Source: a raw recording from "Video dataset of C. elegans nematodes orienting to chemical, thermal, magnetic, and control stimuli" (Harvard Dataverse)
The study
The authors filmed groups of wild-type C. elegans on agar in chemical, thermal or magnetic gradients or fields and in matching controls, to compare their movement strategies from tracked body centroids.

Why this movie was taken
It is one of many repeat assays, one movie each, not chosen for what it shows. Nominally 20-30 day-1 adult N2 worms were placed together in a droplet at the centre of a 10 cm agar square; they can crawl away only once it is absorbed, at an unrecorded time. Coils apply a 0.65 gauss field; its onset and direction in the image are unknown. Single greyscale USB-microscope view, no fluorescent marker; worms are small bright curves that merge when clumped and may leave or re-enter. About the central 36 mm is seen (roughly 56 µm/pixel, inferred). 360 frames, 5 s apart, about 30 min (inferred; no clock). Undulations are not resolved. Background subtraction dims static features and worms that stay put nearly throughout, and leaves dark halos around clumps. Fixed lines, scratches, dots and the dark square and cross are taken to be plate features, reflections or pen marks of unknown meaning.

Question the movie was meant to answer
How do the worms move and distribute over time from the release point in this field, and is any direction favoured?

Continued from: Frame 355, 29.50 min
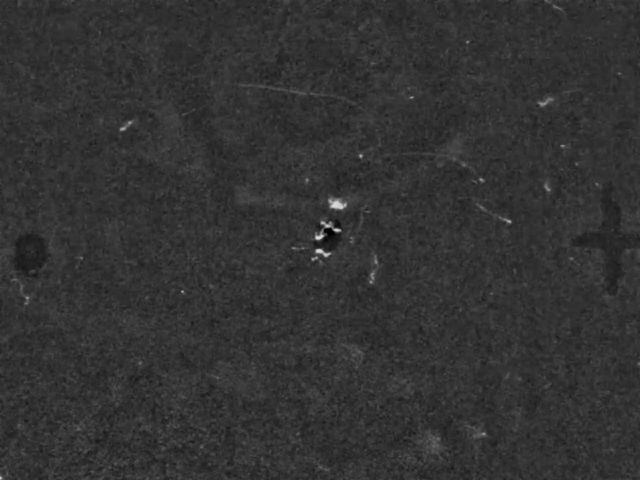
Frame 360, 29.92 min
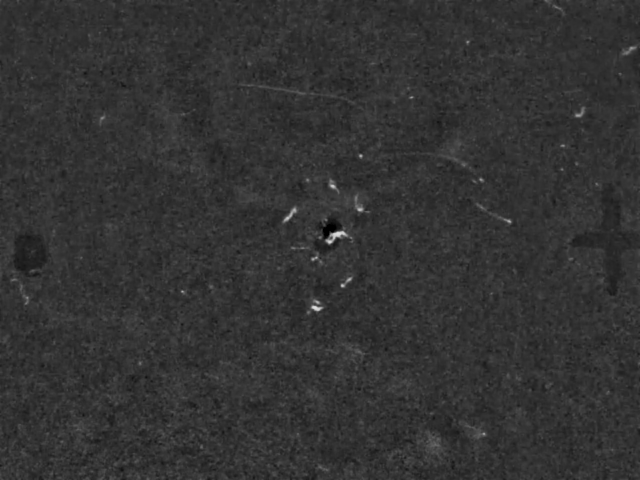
The worms near the release point are now dispersing all around it, and the compact knot reported earlier was only a brief meeting. Within about 10 s the knot stretches and separates, while one body leaves the patch's flank away from the cross and another crawls off from the lower rim. By 29.92 min, single bodies lie on several sides and the remaining cluster is a chain only about 1.2 mm long, probably just a few worms. Such quick separation after contact suggests little liquid or social hold remains on open agar.

The cross-side "leading part" was probably two worms: they move apart, and one curves beneath the patch at about 0.17 mm/s, keeping roughly 3.5 mm from it. Another on a similar path behind is probably the worm from the lower rim. Turning still makes some leavers circle.

Farther out, one worm runs toward the cross side at about 0.22 mm/s to nearly 20 mm, and another goes sideways at 0.17 mm/s, then hooks. The worm on the opposite side curves and fades near 14 mm. Late release with divergent headings favours no clear direction here; testing a field effect needs repeats and controls.

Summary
*C. elegans* crawls by bending its body in a groove held by the agar's thin water film, and steers through reversals and turns. For about 25 minutes, most visible worms stayed in one active clump at the release point. It repeatedly packed, branched and stretched (two lobes at 8.33 min). One or two worms were already outside at the start and alternated long pauses and turns with short runs of 0.1–0.2 mm/s; one crawled back to the clump by about 5.7 min. Others left and returned: one broke free around 12 min and was back by 13.1 min, another was out from 15.5 to 16.75 min, and more followed. By 25.42 min bodies lay on several sides. From 26 min worms made long runs at about 0.15–0.25 mm/s, and the clump split by 29.17 min. By 29.92 min a small chain remained, with single worms around it. The late release could reflect a thinning liquid film, a shift from local search to ranging, or both; neither was measured directly.

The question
Partly. The movie shows clearly how the visible worms were distributed: clumped until about 25 min (8.33 and 25.42 min), then leaving on several sides (28.25 and 29.92 min). Leavers combined fast runs with turns, circling and returns. No favoured direction is evident: early long runs away from the cross were followed by runs toward it and sideways. This cannot exclude a weak bias. Only the last four minutes contain many free runs, worms leave view or merge, and the field's direction and onset are unknown. The late release itself is not a sign of the field: a sham-coil group also dispersed mainly after about 20 min, a field-cancelled group had left its clump by about 20 min, and another group in the same field was still clumped at 30 min. Detecting a field effect would require pooled repeats and matching controls with known field direction.

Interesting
1. The clump changed shape throughout, and several worms that reached open agar crawled back to it. I am fairly confident of both, but not of the cause. Returning from millimetres away points to turning back or attraction to contact as well as any liquid; the dark patch beneath the clump is probably a plate mark and is no evidence for a droplet. Side-view imaging of the liquid, varied droplet volumes and killed worms could separate surface tension from active behaviour.

2. Worms met again on open agar at about 29.3 min and parted within about 20 s. Contact may briefly slow or hold worms even without a droplet, but chance crossings are possible, so confidence is low. Higher-resolution tracking could compare encounter durations with simulated independent walkers, and with the more social *npr-1* mutants.

3. Late leavers were faster mainly because they ran more of the time. Their best 15-s runs were up to about 0.25 mm/s, but the early free worm also reached about 0.2 mm/s; its typical 15-s speed was only about 0.04 mm/s, against 0.13–0.22 mm/s for the tracked late leavers. This could mean a shift to ranging, reported in other work after about 15 min off food (PMC4358340), arousal after confinement, or drier agar. Few worms were free early, so the contrast is only moderately secure. Releasing worms individually at set times after food removal, on agar of controlled dryness, would test this.

